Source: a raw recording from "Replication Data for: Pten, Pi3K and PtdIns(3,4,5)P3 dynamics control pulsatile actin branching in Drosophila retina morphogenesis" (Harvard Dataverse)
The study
The authors film the living Drosophila retina (pupal, inferred; exact age not recorded), mostly one projected stack a minute for about an hour. They compare wild-type eyes with eyes altered in Pten, Pi3K or Rac, using reporters of junctions, F-actin, myosin II, Abi, PIP3, Rac1, Pi3K and Pten. Pi3K makes the lipid PIP3 and Pten removes it.

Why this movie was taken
It is one of several recordings of GFP-tagged Rac1 in pten3 mutant (EGUF method) and wild-type eyes, collected for comparison; it was not chosen as an example. Grey shows where Rac1 protein is, not whether it is active. Single panel, confocal, face-on view of many ommatidia; in general each has four cone cells inside two primary pigment cells, surrounded by lattice cells and bristles. 60 frames about 60 s apart, 0 to 59 min; no stimulus recorded. 0.106 µm per pixel is stated, but whether this applies after downscaling is unclear. Frames are the pixelwise maximum of two smoothed projections, apparently from different depths, so depth is lost. The eye is curved and the slab thin: dark edges or bands, changes in visible area and fading can reflect focus drift or bleaching, and sudden whole-field jumps are probably stage, focus or animal movement. Brightness is not comparable between movies.

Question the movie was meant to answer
Where is Rac1 in the cells of a pten3 mutant retina, and does its distribution or level change over about an hour?

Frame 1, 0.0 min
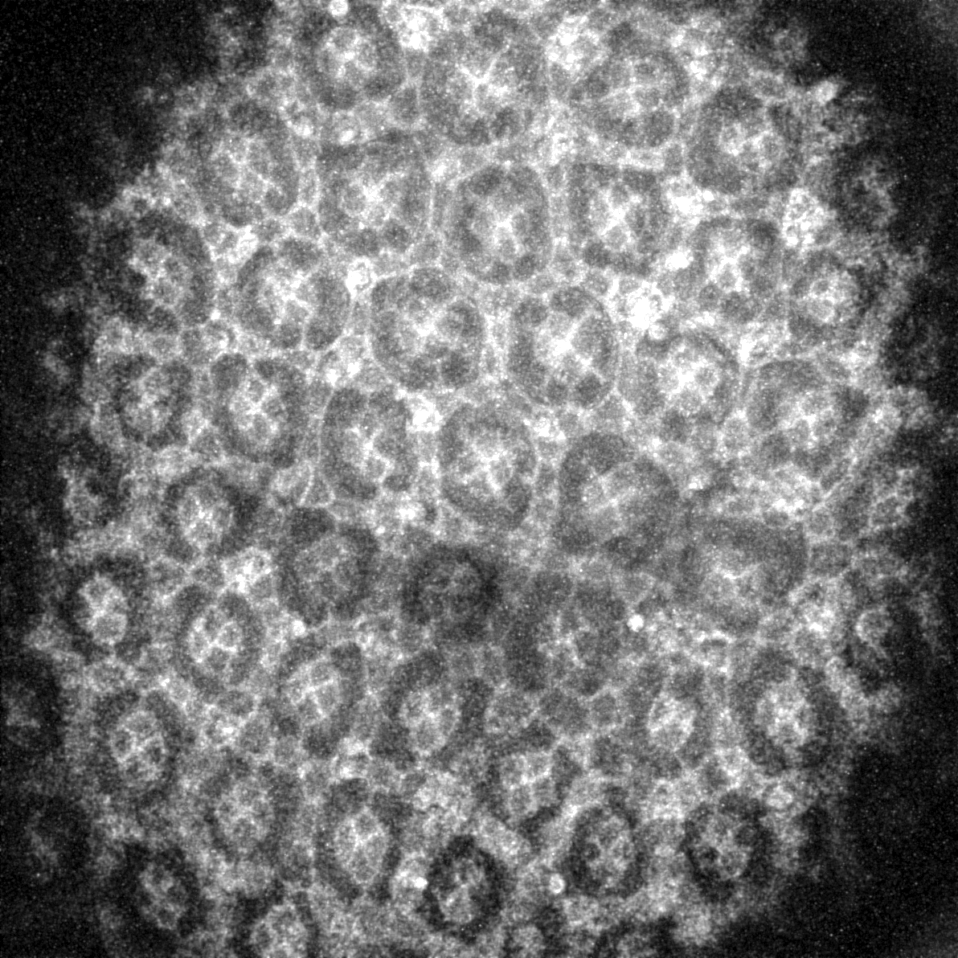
The pupal retina is an epithelium of repeating ommatidia. In each, four cone cells, which later secrete the lens, sit inside two primary pigment cells, and lattice cells and bristle groups fill the spaces between units. In other epithelia, Rac1 cycles between GDP- and GTP-bound forms. When active at the membrane, it recruits the WAVE/SCAR complex, which includes Abi, to drive Arp2/3-branched actin that pushes contacts outward against myosin II tension. PIP3 can favour Rac activation, and Pten removes PIP3, so pten3 cells are expected to hold excess PIP3. The experiment asks whether Rac1 is then placed differently or changes over an hour. The GFP reports where the protein is, not whether it is active.

At the start, Rac1 is present in every cell class but unevenly. It is enriched in the cone cells. In the upper field it is brightest where they meet in a cross, while in the lower field it also outlines each cone cell as a separate rounded compartment; sampled depth on a curved eye probably sets this difference. Rac1 also marks the lattice, where it outlines thin cell borders and is strongest in compact clusters that are probably bristle groups. Primary pigment cells carry a dimmer, diffuse pool, with still darker rounded areas that may be nuclei or other organelles excluding the protein. Much Rac1 therefore appears cytoplasmic, with a junctional fraction on top. The dim band across the middle follows tissue curvature or focus more plausibly than cell type, so levels there cannot be compared.

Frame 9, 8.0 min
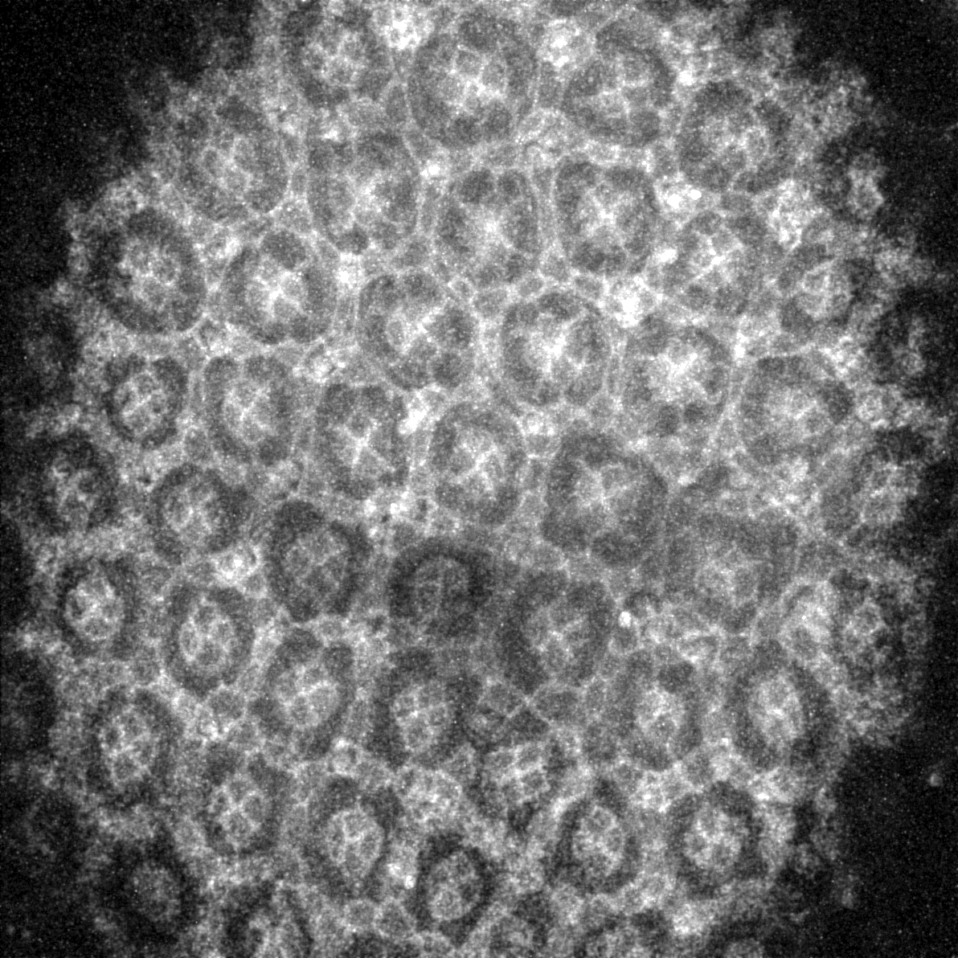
Rac1 keeps its cell-by-cell arrangement over these eight minutes. Cone cells hold their enriched contacts, primary pigment cells keep the dimmer diffuse pool with excluded rounded areas, and bristle groups remain the strongest sites. Because Rac1 in other cells exchanges between membrane and cytosol much faster than this, the stability probably reflects continuous replacement at the same sites rather than immobile protein. No ommatidium visibly loses a cell or rearranges its cone cells.

The whole tissue dims slightly, by about 6%, and evenly, as bleaching would do; nothing suggests that one cell class is losing Rac1.

In the lattice below the dim band, Rac1 outlines a four-way meeting point, a sharp X where two lattice cells and the primary pigment cells of two neighbouring ommatidia touch at nearly one spot. The X is already there in the first minutes and persists through 8 min, so it is a standing junction rather than new recruitment. Single minutes show it more or less crisply because the signal is grainy. More ommatidia also come into view at the margins as the tissue shifts.

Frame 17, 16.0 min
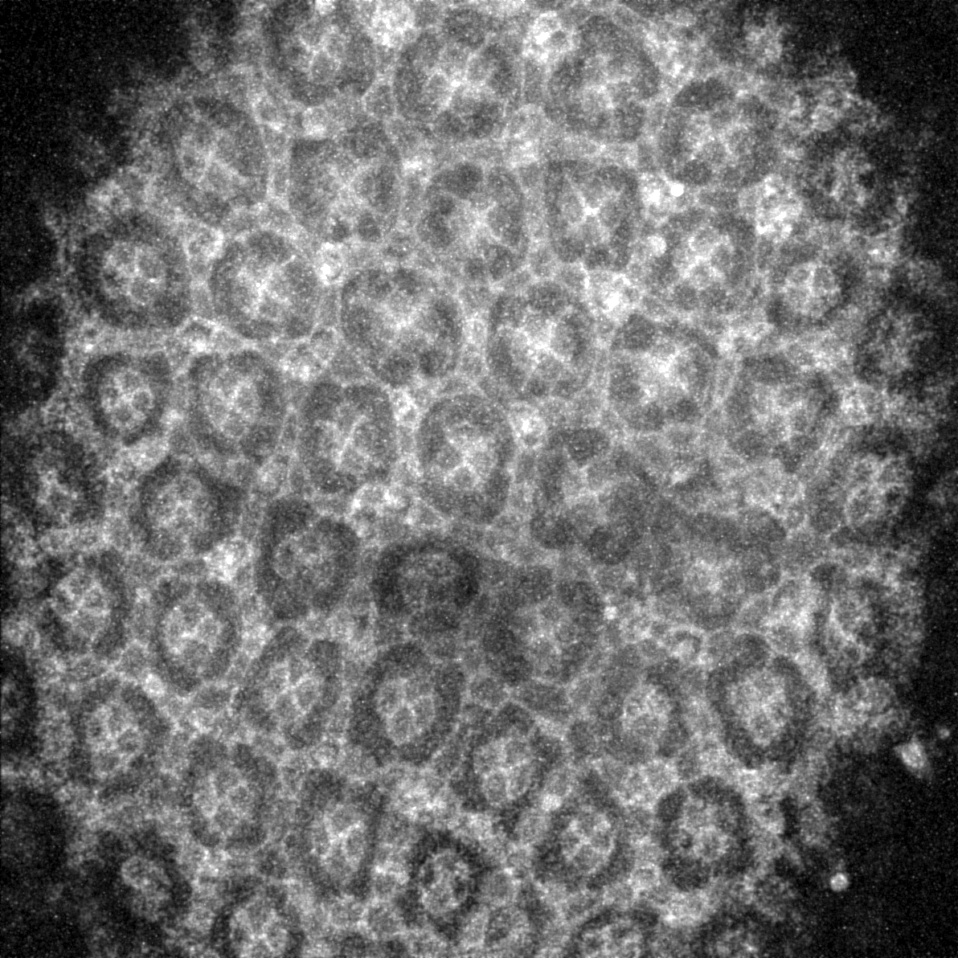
Rac1 keeps its cell-by-cell distribution for another eight minutes. Cone cells still hold more Rac1 than the primary pigment cells around them, bristle groups remain the brightest sites, and no cell visibly leaves. Single arms of the cone-cell cross look sharper or blurrier from minute to minute, but when neighbouring minutes are averaged the same arms persist, so most of this flicker is image noise and not Rac1 moving on and off the contacts. Overall signal is now about 12% below the start.

The four-way lattice junction below the dim band begins to open. The tips of the two primary pigment territories that faced each other across it move slightly apart, and the lattice cells on either side start to share a short contact, still outlined by Rac1. In other fly retinas, lattice contacts lengthen when branched actin pushes against myosin II, so Rac1-driven actin could contribute. This movie reports neither actin nor Rac1 activity, and a slow change in sampled depth could also alter the apparent geometry. If excess PIP3 is altering Rac1, it produces no progressive redistribution over these 16 minutes.

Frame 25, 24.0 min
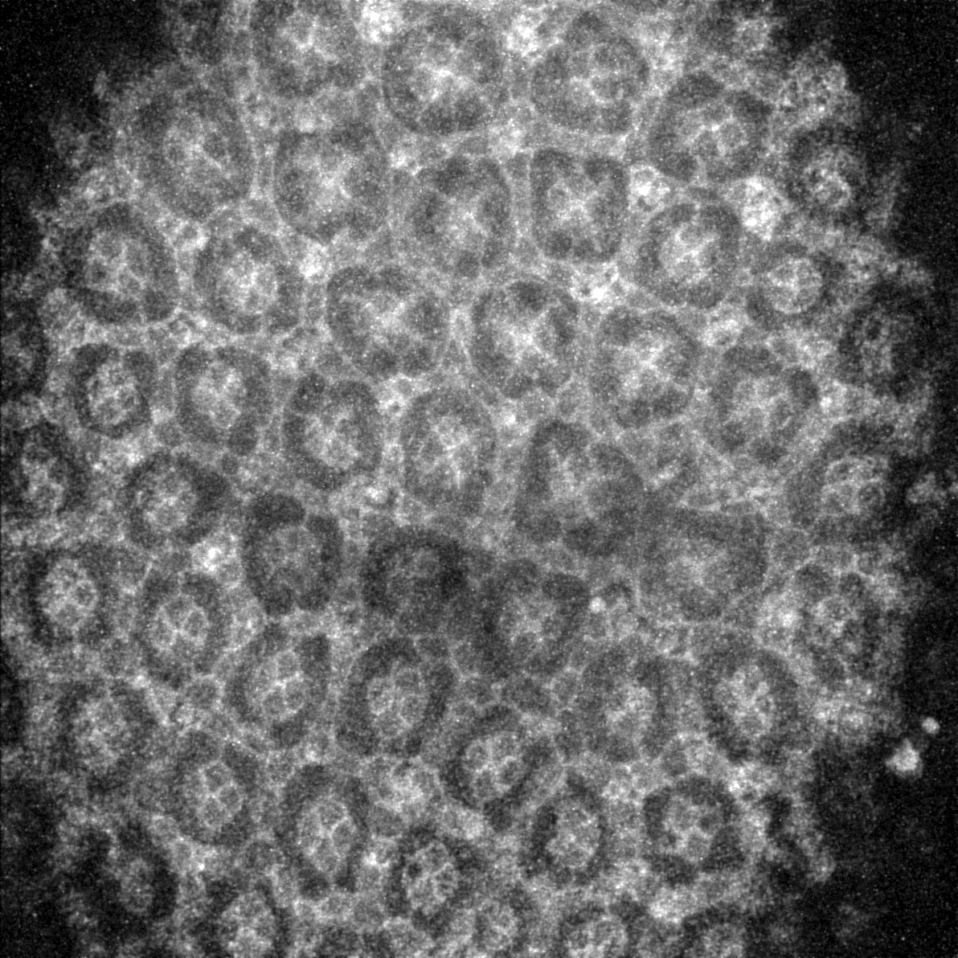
Rac1 stays in the same cells through 24 min. Cone cells in the lower field and toward the margins appear as rounded compartments with dimmer interiors and Rac1 around their borders, while those in the upper field show mainly a central cross. Both patterns were present from the start and each ommatidium keeps its own, so Rac1 is not moving from central contacts to the outer cortex. The outlines support a cortical pool around each cone cell, including where it meets the primary pigment cells, and the difference between regions probably reflects the level at which the slab cuts these tall cells on a curved eye.

The lattice junction below the dim band continues to open, so the two flanking lattice cells now share a short Rac1-lined contact between the two ommatidia. This is a slow, small change, and nothing here shows what drives it. Bristle groups remain the brightest sites and primary pigment cells remain dim. The tissue as a whole is about 19% dimmer than at the start, with cone and primary pigment cells fading at similar rates. Excess PIP3 is therefore still not accompanied by any sustained redistribution of Rac1, although its activity could change unseen.

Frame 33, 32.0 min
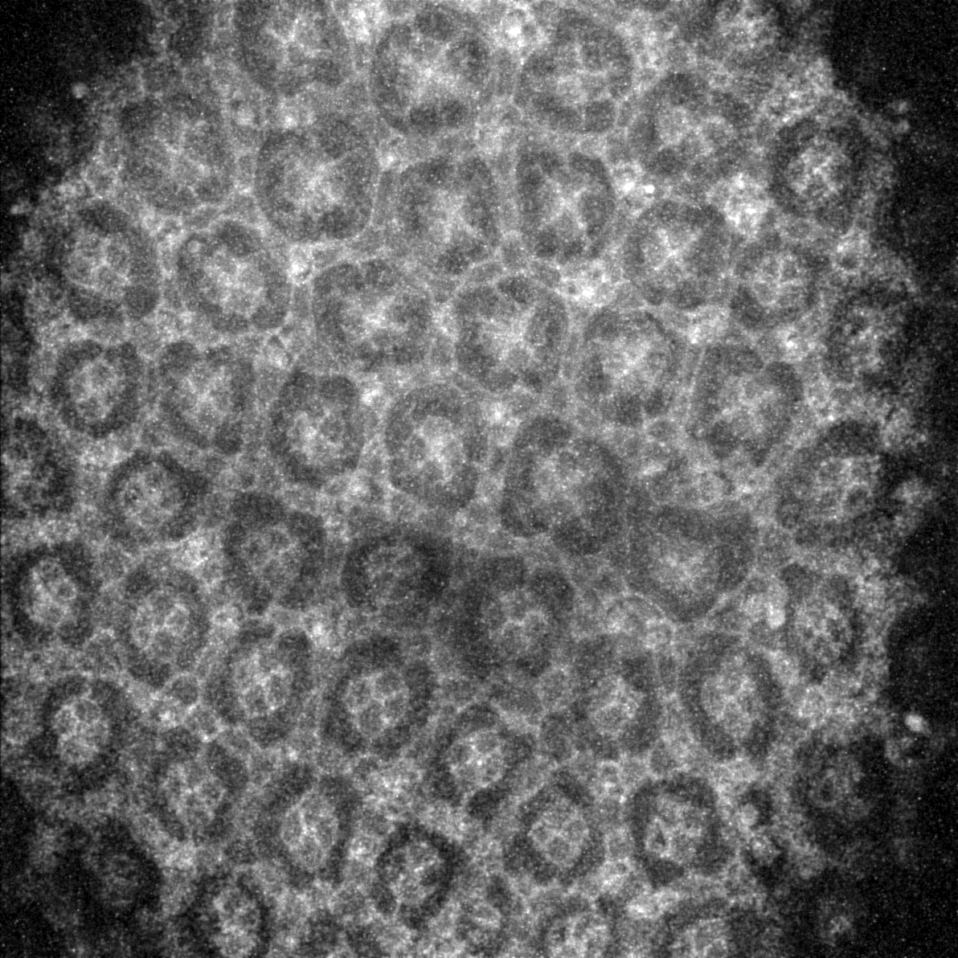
Rac1 shows no net redistribution through 32 min: cone cells remain richer than the primary pigment cells encircling them, bristle groups stay the brightest sites, and the lattice keeps its thin outlines. Single minutes make the lower-left cone contacts look sharp or grainy, but their averaged outlines stay the same, so the movie gives no good evidence that Rac1 is cycling on and off them at this scale. The four-cell cone groups persist, and none that can be followed makes the central-contact swap that younger wild-type cone cells undergo (PMC5443664). The overall signal is about a quarter below the start.

Just below the dim band, toward the right, a large rounded lattice or bristle-group profile is now more clearly outlined. I read this as a cell border entering the slab, not new Rac1 recruitment. The darkest patch of the band does not travel with the cells. While the ommatidia slide sideways it moves only about half as far, so the ommatidium that was darkest at the start has partly regained signal relative to its neighbours. The darkness therefore belongs to the optical path or the tissue surface more than to Rac1 in particular cells.

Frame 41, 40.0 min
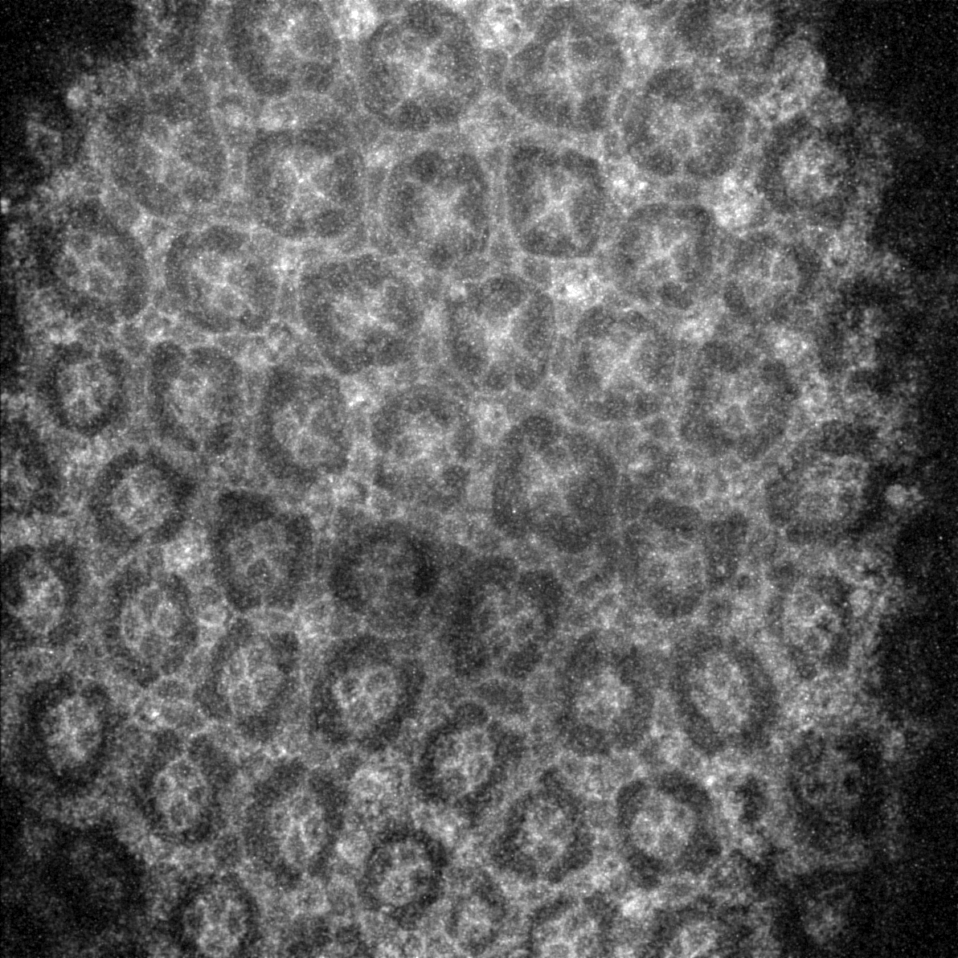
Rac1 remains in the same cells through 40 min. Cone groups in the upper field keep their crosses and those in the lower field keep Rac1 around each cone cell, and contacts stand out from the cone-cell interiors as much as before. Apparent switches between these patterns from one minute to the next are mostly graininess in a fading signal, which is now about 30% below the start. Cone cells, primary pigment cells and bristle groups all fade, so this resembles bleaching or focus change more than Rac1 leaving one kind of cell. A marginal ommatidium at lower left is fading further as the tissue drifts sideways and the slab cuts it differently.

The large rounded profile below the dim band has lost its clear outline, consistent with a border that only passed through the slab. The ommatidium just above it abruptly looks narrower in the last minute. A change within one frame is too fast and too isolated to read as primary pigment cells contracting. The four-cell cone groups that can be followed stay intact, so their organization shows no progressive change despite Pten loss.

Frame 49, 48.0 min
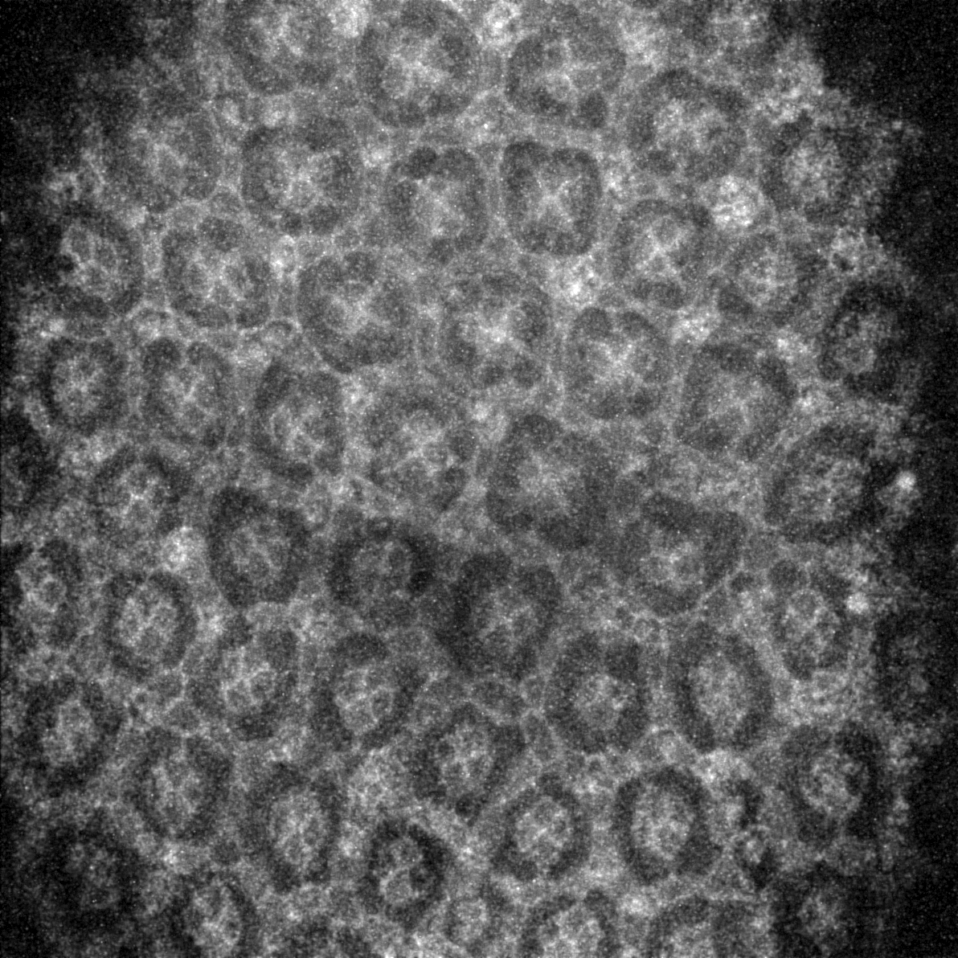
Rac1 still shows no progressive redistribution at 48 min. Cone cells stay richer than the primary pigment cells around them, bristle groups stay brightest, and the cone groups that can be followed keep their members, while the whole field is about a third dimmer than at the start. At the lower-right margin, an ommatidium that was barely resolved gradually gains a distinct Rac1-rich cone group inside a darker primary pigment ring, and the faded lower-left one partly returns. Margins gaining signal while the centre loses it fit a curved eye tilting or drifting through the slab better than Rac1 being made or lost in those cells.

The ommatidium below the dim band that looked narrower at 40 min is broad again by 41 min, with the separate dark patch rejoining its primary pigment territory. This supports the earlier view that these cells did not contract. Its cone contacts briefly sharpen into a short line around 44 min, then blur. Transient Rac1 recruitment is possible, but nothing accumulates. If excess PIP3 alters Rac1 activity here, protein location does not reveal it.

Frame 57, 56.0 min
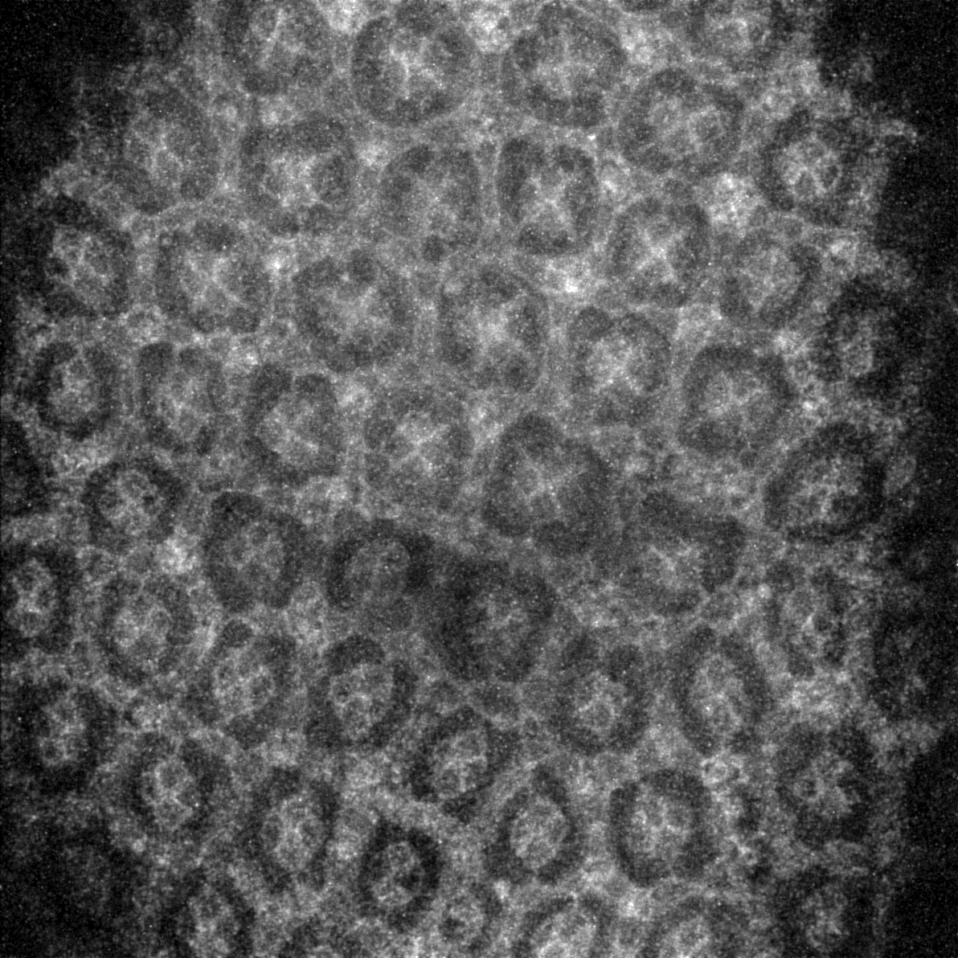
Rac1 shows no lasting redistribution as the hour closes. Cone cells remain richer than their primary pigment cells, bristle groups stay brightest, and the cone groups that can be followed keep four members. In the lower-left ommatidia, Rac1 still outlines rounded cone cells; single minutes look patchier as the signal fades, now nearly 40% below the start, but the underlying outlines persist.

The lattice just below the dim band keeps its thin Rac1-lined borders, although they look fainter in single frames. The junction that began as a four-way point now shows a distinct short contact between its two lattice cells, with the primary pigment territories of the neighbouring ommatidia held apart. The corner ommatidium at lower left fades again, as expected if the edge of the curved eye is leaving the slab.

Pten loss is therefore compatible with a stable cell-level Rac1 pattern here. Whether that pattern differs from wild type, or hides altered Rac1 activity, needs matched recordings and an activity reporter.

